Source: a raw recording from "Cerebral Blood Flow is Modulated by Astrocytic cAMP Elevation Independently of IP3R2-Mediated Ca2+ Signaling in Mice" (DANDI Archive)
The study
Astrocytes wrap the brain's blood vessels. The authors ask whether a rise in astrocyte cAMP changes vessel diameter, and whether this needs calcium release through IP3 receptor type 2. Mouse cortical astrocytes express bPAC, a bacterial enzyme that makes cAMP under blue light.

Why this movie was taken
It is one of several recordings in which bPAC mice receive a 25 ms blue-light pulse while astrocyte cAMP is imaged; it was not picked for what it shows and may be uneventful. Male C57BL/6j mouse, 11 weeks, ketamine-xylazine anaesthesia; somatosensory cortex from above, one-photon macroscope, 560 nm excitation. Left: Pink Flamindo fluorescence in astrocytes (brighter when cAMP rises); vessels are dark, single cells unresolved. Right: smoothed brightness change from the first 18 s, -4% (black) to +4% (white), mid-grey none. Blood volume, movement and bleaching also alter brightness; neither motion nor bleaching is corrected. The clip runs 0 to 119.2 s, 150 frames about 0.8 s apart, each averaging 4 raw frames, excerpted from a longer recording. The pulse is expected at about 19 s, inferred from other recordings, not stored here. No spatial scale; the picture may be rotated or mirrored.

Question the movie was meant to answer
Does the astrocyte cAMP signal change after a brief blue-light pulse and, if so, when, where and in which direction?

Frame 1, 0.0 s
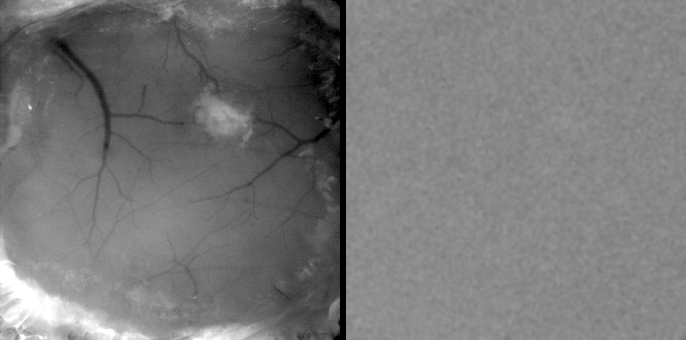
Astrocytes fill the somatosensory cortex beneath this window, and their endfeet ensheathe the vessels that penetrate it, placing them between neurons and the blood supply. Their cAMP level normally reflects a balance: adenylyl cyclases driven by Gs-coupled receptors (for noradrenaline or adenosine, for example) make it, and phosphodiesterases break it down. Here bPAC adds a light-switched cyclase that bypasses those receptors, so a 25 ms pulse should raise cAMP inside astrocytes directly. In other work bPAC stays active for seconds to tens of seconds after light, so cAMP should outlast the flash. The study then asks whether vessels respond, and whether that needs IP3R2-dependent calcium release.

Pink Flamindo gives a diffuse glow from many overlapping astrocytes, crossed by branching surface vessels that look dark because haemoglobin absorbs the light. The compact bright patch near the vessel branches is probably dense sensor expression or altered tissue, perhaps an injection site; its brightness alone does not mean high cAMP.

The cortex is at rest, before the expected pulse. The change map is nearly uniform mid-grey with only fine noise, so astrocyte cAMP and blood volume show no regional departure from baseline. Ketamine-xylazine probably keeps noradrenergic drive low, favouring a quiet starting level.

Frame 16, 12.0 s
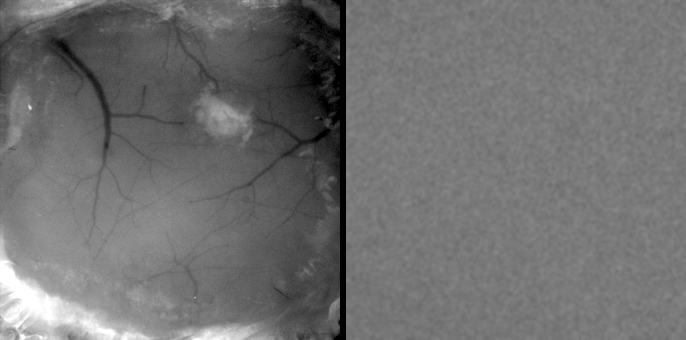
The astrocyte network stays near its resting cAMP level, with no sign that synthesis is outpacing breakdown anywhere in this cortex before the expected pulse. Pink Flamindo shows no local rise around the vessels, at the bright patch or across the open parenchyma. The surface vessels also keep their calibre and branching pattern as far as this view can resolve, so no large dilation or constriction is under way.

The whole field ends slightly darker, by roughly half a percent, mostly in the last couple of seconds. A real fall in astrocyte cAMP could do this, but so evenly over vessels and tissue alike it more likely reflects a small change in illumination or bleaching. A rise in blood volume would probably darken vessel-rich areas more.

This steadiness also suggests that the 560 nm imaging light is not strongly driving bPAC, which in other work responds mainly to blue, though slow basal cAMP production cannot be excluded.

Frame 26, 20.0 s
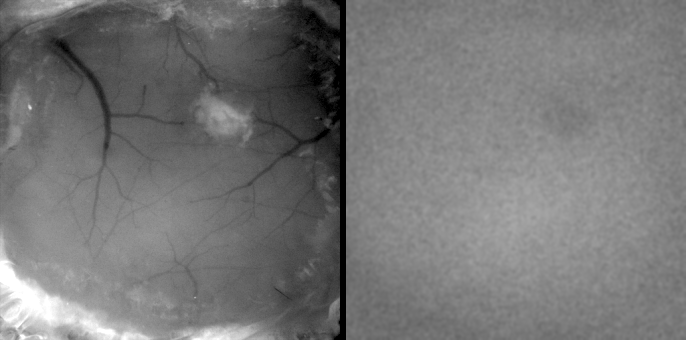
Astrocytes across much of the cortex now probably begin accumulating cAMP as bPAC switches on. Pink Flamindo holds its resting level through 18.4 s, starts up at 19.2 s in the parenchyma between the major vessel branches, and by 20.0 s stands about 1% above baseline there, roughly 1.2% above its level just before the rise, fading toward the window edge. This abrupt onset fits the expected pulse, and the smooth gradient fits synthesis graded by light dose or bPAC expression rather than a wave passing between cells.

The speed calls for caution: blue light can briefly photoswitch red sensors built on mApple, as Pink Flamindo is, and stray pulse light could contribute. In cultured cells blue light alone raised Pink Flamindo little (PMC5544736), and photoswitching of another mApple sensor faded within about a second (PMC11095934), so persistence or further growth would favour real cAMP accumulation.

The bright patch rises only about half as much, in percent, as its surroundings, which weakens my suggestion of dense sensor expression there; altered, autofluorescent tissue diluting the sensor's change now seems likelier. Vessel calibre shows no resolvable change, and the rise does not trace the vessels, arguing against blood volume as its main cause.

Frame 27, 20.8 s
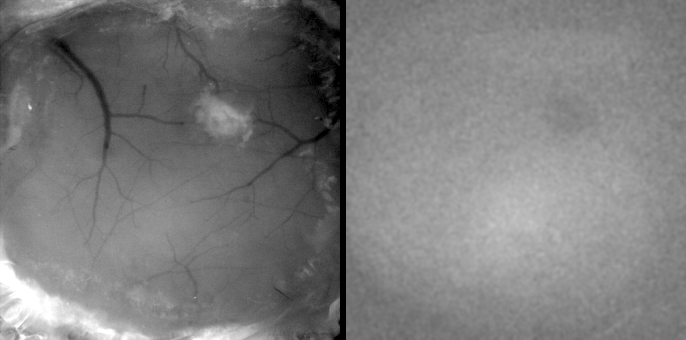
Astrocytes in the central parenchyma probably keep gaining cAMP, with bPAC still making it faster than phosphodiesterases can remove it. Pink Flamindo climbs in 0.8 s from about 1% to 1.7% above baseline at its centre. The increase is greatest where the signal was already highest, between the major vessel branches, and smaller toward the window edge. A fixed centre growing in place suggests that each astrocyte responds to its own light dose and bPAC level, rather than a wave spreading from cell to cell.

Continued growth after a 25 ms pulse argues against stray light and weakens simple sensor photoswitching, which should peak almost at once and then fade. Each frame averages several exposures, so a sudden step could spread over two frames, but this is already the third rising frame, with steps of about 0.5%, 0.8% and 0.8%.

The bright patch rises too, by roughly two-thirds of its surroundings' percentage, as expected if extra static background dilutes the sensor's change. Vessels show no resolvable calibre change and leave no imprint on the change map, so a blood-volume response is not yet evident.

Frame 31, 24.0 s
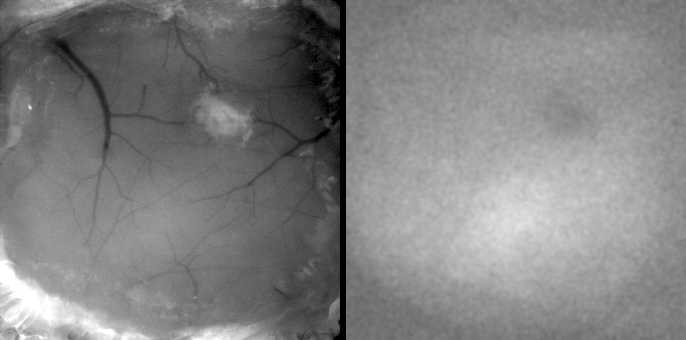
Astrocytes in the central parenchyma go on accumulating cAMP, most likely because bPAC stays active well after the pulse and still outpaces phosphodiesterases. Pink Flamindo climbs through every frame, from about 1.7% to 2.7% above baseline at the centre, or about 3% above its level just before the rise. The largest gains come before about 22.4 s, then growth slows. Decaying bPAC activity, faster cAMP breakdown as its level rises, or slow sensor binding could each explain this slowing.

A climb lasting about 5 s makes brief photoswitching an unlikely main cause, because in another mApple-based sensor it faded within about a second (PMC11095934).

The centre stays fixed while the surrounding tissue brightens in proportion, again favouring local synthesis over a travelling wave. Some of this gradient may instead reflect how much sensor stands above background fluorescence. The bright patch rises with its surroundings but by only about two-thirds of their percentage, so it is not wholly unresponsive.

Vessels show no resolvable calibre change or imprint on the map, though a diffuse fall in capillary blood volume could contribute some brightening.

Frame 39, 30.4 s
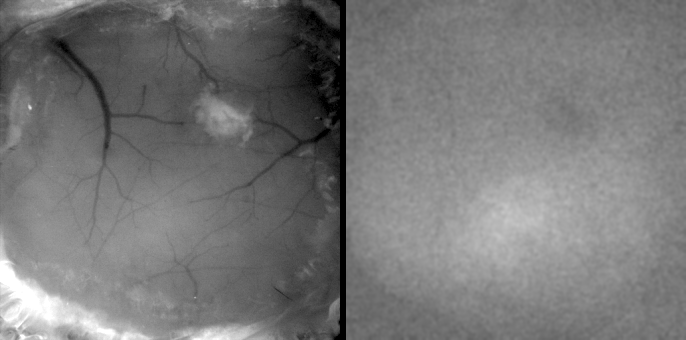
Astrocyte cAMP probably passes its peak here and begins to fall, as bPAC activity decays and phosphodiesterases start to outpace it. Pink Flamindo holds near 2.7% above baseline at the centre until about 26.4 s, then declines to roughly 1.8% by 30.4 s. The centre stays in place as it dims, so the signal gives no sign of moving between astrocytes.

The decline is not simply proportional: outer cortex, which had risen less than half as much, loses about two-thirds as much as the centre and is already close to baseline. cAMP breakdown alone should remove most where most had accumulated, so a broad darkening probably adds to it, either rising capillary blood volume absorbing more light or uncorrected bleaching. The apparent peak may therefore come earlier than the true cAMP peak.

The large vessel supports a small vascular contribution: from 28.8 to 30.4 s its lumen is about 0.15 to 0.2% darker than the tissue beside it, weak but above the noise and absent at the cAMP peak. Slight dilation, more red cells or less oxygenated blood, beginning about 10 s after the expected pulse, could each cause this. No calibre change is resolvable, so dilation remains a possibility.

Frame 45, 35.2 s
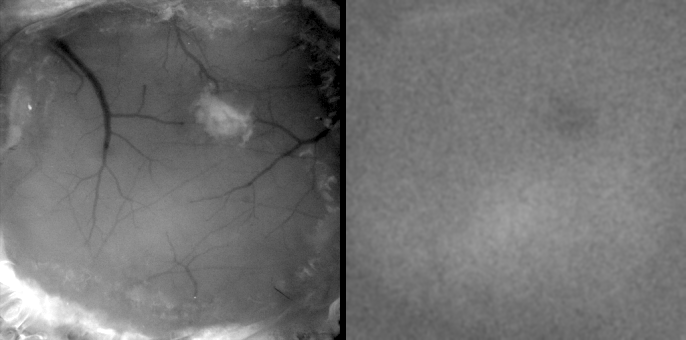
Astrocyte cAMP probably continues to fall, with phosphodiesterases now removing it faster than the fading bPAC replaces it. Pink Flamindo declines at the centre from about 1.8% to roughly 0.8% above baseline, while the responding area keeps its place and loses contrast with its surroundings. That shrinking difference supports local clearance better than a uniform darkening alone would, and still gives no sign of spread between astrocytes. The contrast has fallen to about half its peak, some 10 s after it; in neurons, bPAC-driven currents after a 50 ms flash halved in about 10 s (PMC8522238), so bPAC shut-off and cAMP clearance could set this pace.

Outer cortex also dims and now sits slightly below baseline, but that is about where it lay just before the rise, so no extra bleaching or blood-volume loss is needed to explain it yet. The bright patch falls to about 0.6% below baseline, a little under its own level before the pulse.

The dark trace along the large vessel fades from 31 s, with only a weak return near 33.6 s, so any extra blood absorption there was brief. Calibre shows no resolvable change, so evidence for dilation remains weak.

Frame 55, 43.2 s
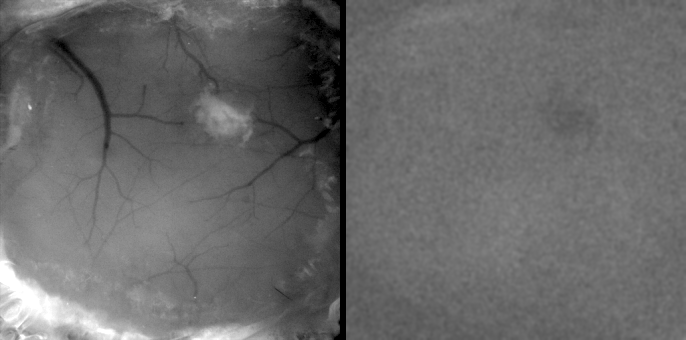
Astrocytes in the responding parenchyma have probably cleared most of their extra cAMP, about 24 s after the expected pulse, as bPAC activity wanes and phosphodiesterases bring the level back toward rest. Pink Flamindo at the centre slides gradually from about 0.8% above baseline to just below it, and by 43.2 s the centre stands only about 0.4% above surrounding cortex, down from 1.8% at its peak. This lost contrast is better evidence of local clearance than the absolute level, because a shared drift would lower both regions together.

Outer cortex drifts to about 0.5 to 0.6% below baseline, now under its own level before the pulse, so bleaching or a diffuse blood-volume increase is likely. The bright patch goes from about 0.6% to 0.9% below, changing less than the centre, so not all the central loss is shared drift.

A small cAMP excess persists here, and PKA-driven effects could outlast the signal. The earlier dark trace along the large vessel does not return; its lumen instead becomes very slightly brighter than nearby tissue at about 36 to 38 s, then matches it again. Surface vessels show no resolvable calibre change.

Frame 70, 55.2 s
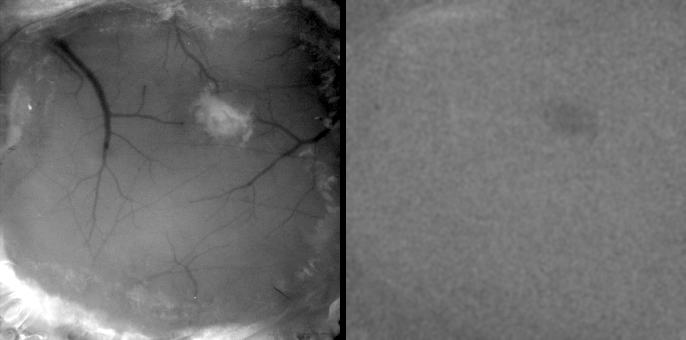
Astrocytes in the responding parenchyma have now probably returned to near-resting cAMP, with bPAC activity largely spent and any remaining synthesis matched by phosphodiesterases. The central excess of Pink Flamindo falls to about 0.2% over surrounding cortex by about 49 s and to none that can be measured by 54 s, and no second rise or spread to neighbouring astrocytes follows. A small residual elevation could still lie below detection.

Cortex as a whole stops darkening: it hovers about 0.6% below baseline, flickering between frames, and ends marginally brighter than at 43.2 s. Steady bleaching alone therefore does not explain the earlier decline, and fluctuating illumination or blood volume probably contributes.

The bright patch follows the same flicker but recovers less, so its deficit relative to its surroundings widens from about 0.3% to 0.45%. Part of its loss is therefore its own, perhaps bleaching of autofluorescent tissue, which makes it a poor gauge of shared loss.

A faint brighter trace appears along the large vessel near 46 s and again near 54 s, about 0.2 to 0.3% above nearby tissue, with a fainter one on the separate vessel tree at the same times. Brief shared changes in blood absorption are likelier than sideways movement, but no calibre change is resolvable, so constriction is not established.

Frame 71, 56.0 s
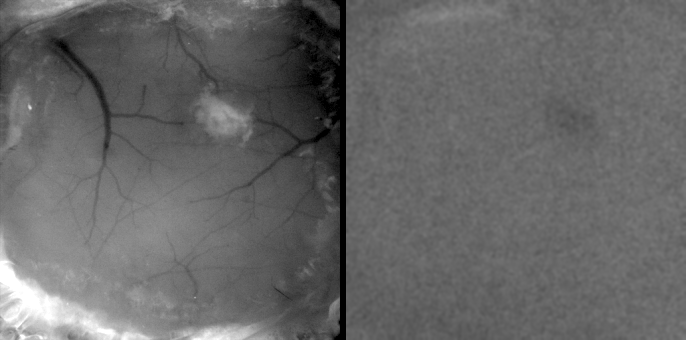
Astrocyte cAMP shows no new change here and probably remains near rest. Pink Flamindo darkens by roughly 0.4% in a single 0.8 s step, almost evenly across the former responding centre, the outer cortex and the vessels, with no regional pattern returning. bPAC decay and phosphodiesterase clearance would be expected to act more gradually and mainly where cAMP had accumulated, so a shared cause such as fluctuating illumination is likelier. A rapid, diffuse blood-volume change cannot be excluded, but it would probably mark vessel-rich areas more.

The step is larger than the usual frame-to-frame flicker of about 0.1%, in fact the largest single-frame shift so far, but its evenness gives no reason to read it as a biological event. It also means the marginal recovery at 55.2 s should not be read as cortical physiology. The bright patch stays darker than its surroundings, though with slightly less contrast, and surface vessels show no resolvable calibre change.

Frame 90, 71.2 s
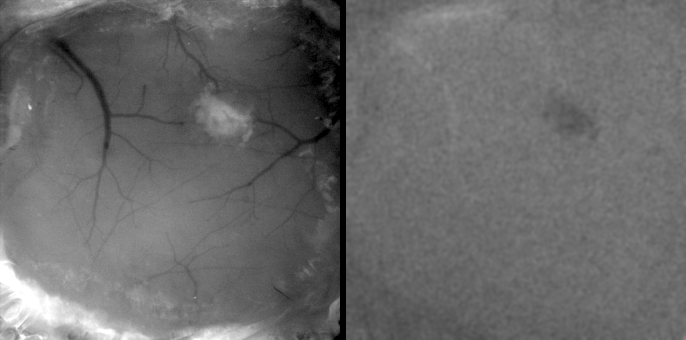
Astrocyte cAMP probably stays near rest, with bPAC synthesis and phosphodiesterase breakdown back in balance: Pink Flamindo shows no renewed rise in the former responding centre, and the broad field recovers only slightly from the 56.0 s dip, within its earlier flicker.

The large surface vessel now stands out. A faint brighter trace comes and goes, then marks most of its trunk at 66.4 s, about 0.4% above its surroundings, and weakens by 71.2 s without vanishing. The separate vessel tree beyond the bright patch brightens with it, by about a third as much. Because the signal follows dark lumens rather than spreading through parenchyma, less light absorption by blood is likelier than astrocyte cAMP. Slight narrowing, fewer red cells or, in veins, better-oxygenated haemoglobin could each do this. No obvious dark companion edge accompanies it, and two trees running in different directions share it, which makes sideways movement unlikely; a focus shift remains possible.

No calibre change is resolvable, so constriction is unproven. The trace becomes lasting only some 45 s after the expected pulse, after weaker, brief appearances, so it may be spontaneous vascular variation rather than a bPAC effect. The bright patch stays about 1% below baseline.

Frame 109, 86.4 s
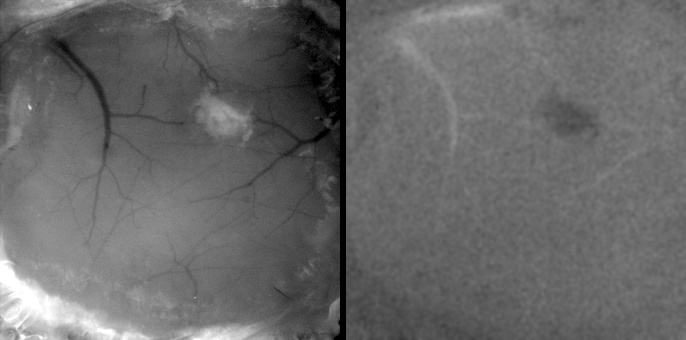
Surface vessels probably absorb slightly less light relative to the surrounding tissue, while astrocyte cAMP shows no renewed rise: Pink Flamindo stays about 0.8% below baseline in the former responding centre, much as in outer cortex. The large vessel's brighter trace persists and, with some flicker, strengthens to roughly half a percent above its surroundings by 86.4 s, when fainter traces are clear along its side branch and the separate vessel tree beyond the bright patch.

Vessels running in different directions change together, so sideways movement is unlikely and purely local variation less so. Focus drift also fits poorly: blurring should affect both trees almost equally, yet the large vessel gains more than twice as much. Slight narrowing, fewer red cells or better-oxygenated blood could explain it. However, the trunk sits only around baseline while tissue lies below, so parenchymal bleaching may create part of the contrast. A streak strengthening at the window margin has no such vascular explanation and may reflect changes in the tissue or window edge.

The trunk's dark lumen has lost about 4% of its contrast, while its apparent width differs by less than 1% from baseline, so delayed constriction remains a guess. The bright patch stays over 1% below baseline.

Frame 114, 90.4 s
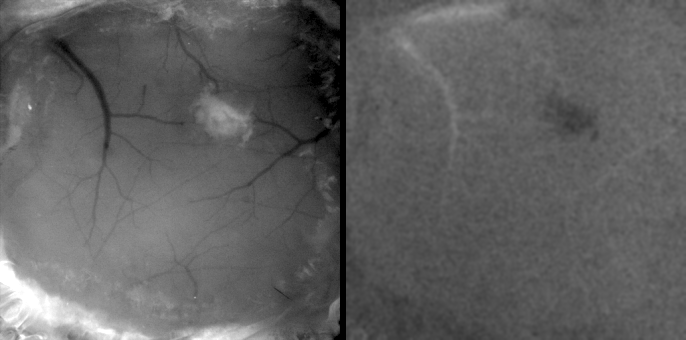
Surface vessels probably still absorb slightly less light than at baseline, while astrocyte cAMP shows no renewed rise. The large vessel's brighter trace persists through every frame: it weakens around 88.0 s, is clear again along the trunk and side branch at 89.6 s, and still stands about half a percent above its surroundings at 90.4 s, although the whole field darkens in that frame. The trace has swelled and faded irregularly since about 37 s, often about 8 s apart. That is close to the roughly 0.1 Hz of spontaneous vasomotion described in cortex (PMC11023696), so vasomotion is plausible, though heartbeat and breathing, sampled unevenly by these averaged frames, could contribute.

The persistent part still fits slight narrowing, fewer red cells or better-oxygenated blood, but no calibre change is resolvable.

Pink Flamindo ends about half a percent lower across the former responding centre and outer cortex alike, in steps at 88.0 and 90.4 s. That shared drop argues against astrocytes selectively losing cAMP where bPAC had raised it, and bleaching, illumination or diffuse blood volume is likelier. The bright patch falls with the field to about 1.7% below baseline, still under its surroundings.

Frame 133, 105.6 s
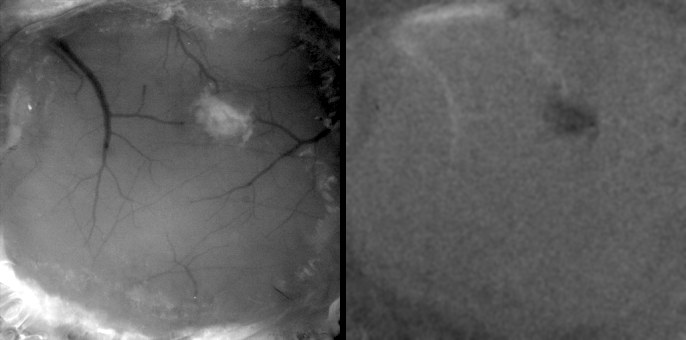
Astrocyte cAMP probably remains near rest: more than 80 s after the expected pulse, Pink Flamindo shows no renewed rise or local fall where bPAC had acted. The whole cortex keeps darkening slowly to about 1.2% below baseline, with flicker on top, and the former responding centre moves with it. Gradual bleaching or a diffuse increase in blood absorption fits this better than a change in astrocyte signalling.

Light absorption by the surface vessels keeps fluctuating. The large vessel's brighter trace weakens by 95.2 s, reaches its strongest so far at 100.8 to 101.6 s, about 0.65% above nearby tissue along its trunk and side branch, then drops to about 0.3% by 105.6 s, less than at 90.4 s. The peak at 86.4 s was therefore one high point in a fluctuation rather than a building constriction.

Slow vasomotion, pulsation or breathing movement could each produce this. The separate vessel tree tends to brighten and dim with the trunk but less strongly, which favours a shared vascular influence. The streak at the window margin stays strong while the trunk fades, so steady focus drift cannot explain the fluctuation. At 105.6 s the vessel leading to the bright patch still shows a faint trace. Calibre shows no resolvable change, and the patch is now nearly 2% below baseline.

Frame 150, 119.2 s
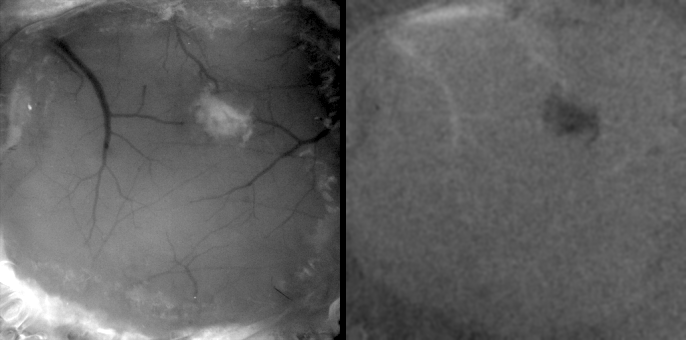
Astrocyte cAMP probably remains near rest to the end of the clip, about 100 s after the expected pulse. Pink Flamindo shows no second rise. Cortex where bPAC had acted lies about 1.2% below baseline, close to its neighbours, after a shared low near 114 s and a brief partial recovery near 117.6 s.

Surface vessels still absorb slightly less light relative to tissue. The large vessel's trace firms by 108.0 s, is again clear at 116 to 116.8 s, then fades by 119.2 s to about 0.4%, while the separate tree and the vessel leading to the bright patch keep steadier traces of about 0.2%. This fits a persistent offset with vasomotion, pulsation or movement on top. Trunk width stays within about 1% of its starting value, so the movie settles neither constriction nor dilation.

Overall, the astrocytes probably made one broad, stationary cAMP transient: onset at 19 to 20 s, peak near 24 to 26 s, half gone by about 36 s and regional contrast nearly lost by about 50 s. Without a bPAC-free control, some contribution from light or blood volume remains possible, and IP3R2 calcium release is untested here.

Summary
Astrocytes set cAMP by balancing cyclase synthesis against phosphodiesterase breakdown; bPAC adds a cyclase that blue light switches on without receptors. Through 18.4 s these cortical astrocytes stayed near rest, apart from a field-wide darkening of about half a percent. Pink Flamindo began to rise at 19.2 s and by 20.0 s was about 1% up, strongest in parenchyma between the major vessel branches. It reached about 2.7% by 24 to 26 s, roughly 3% above its level just before the rise, most likely because bPAC stayed active after the pulse and outpaced breakdown. The signal then fell in place: its regional contrast halved by about 36 s and was nearly gone by 50 s, as expected if bPAC activity decays and phosphodiesterases clear cAMP. The centre never moved, favouring local synthesis over a wave between astrocytes. Cortex then darkened further, to about 1.2% below baseline, probably through bleaching, illumination or blood volume. The large vessel was briefly darker than nearby tissue at about 29 to 30 s. Vessels brightened transiently from about 37 s and lastingly, with fluctuation, from about 65 s, without resolvable calibre change.

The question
Partly. The astrocyte signal changes clearly: it rises from 19.2 s, close to the expected pulse, peaks around 24 to 26 s and loses its regional contrast by about 50 s. The 24.0 s frame shows the broad rise centred in parenchyma, against a uniform map at 0.0 s and little of that pattern at 43.2 s. A second recording of this mouse shows a similar rise in the same place. Growth over several seconds makes stray light or brief photoswitching an unlikely main cause, and blue light alone raised Pink Flamindo little in cultured cells (PMC5544736). The movie cannot prove that the whole change is cAMP: pulse time is inferred, blood volume and bleaching are uncorrected, and no bPAC-free control is shown. It settles neither vessel diameter nor IP3R2 dependence.

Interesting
1. The signal's regional contrast halved about 10 s after its peak, similar to the 10 s half-time of bPAC-driven currents in neurons (PMC8522238). bPAC shut-off and phosphodiesterases may together set the pace. Moderate confidence. Repeat with a phosphodiesterase inhibitor, a cAMP-insensitive sensor and bPAC-free mice.

2. Surface vessels in separate trees brightened relative to tissue long after the pulse, by about half a percent in the large vessel at 86.4 s, and fluctuated together to the end (119.2 s). Slight narrowing, fewer red cells or better oxygenation are possible; parenchymal bleaching may add to it, but simple shift or blur fits poorly. This late trace was almost absent in the second recording of the same mouse despite a similar astrocyte rise. Low confidence that bPAC caused it. Measure diameter and red-cell flow by two-photon imaging, with sham pulses.

3. The bright patch near the vessel branches rose only about two-thirds as much, in percent, as its surroundings, then darkened beyond them, to nearly 2% below baseline by 105.6 s. It may be scarred or autofluorescent tissue whose background dilutes the sensor's change and bleaches faster. Moderate confidence that it differs, low on why. Compare imaging without pulses, emission spectra, and histology for GFAP, sensor and bPAC.

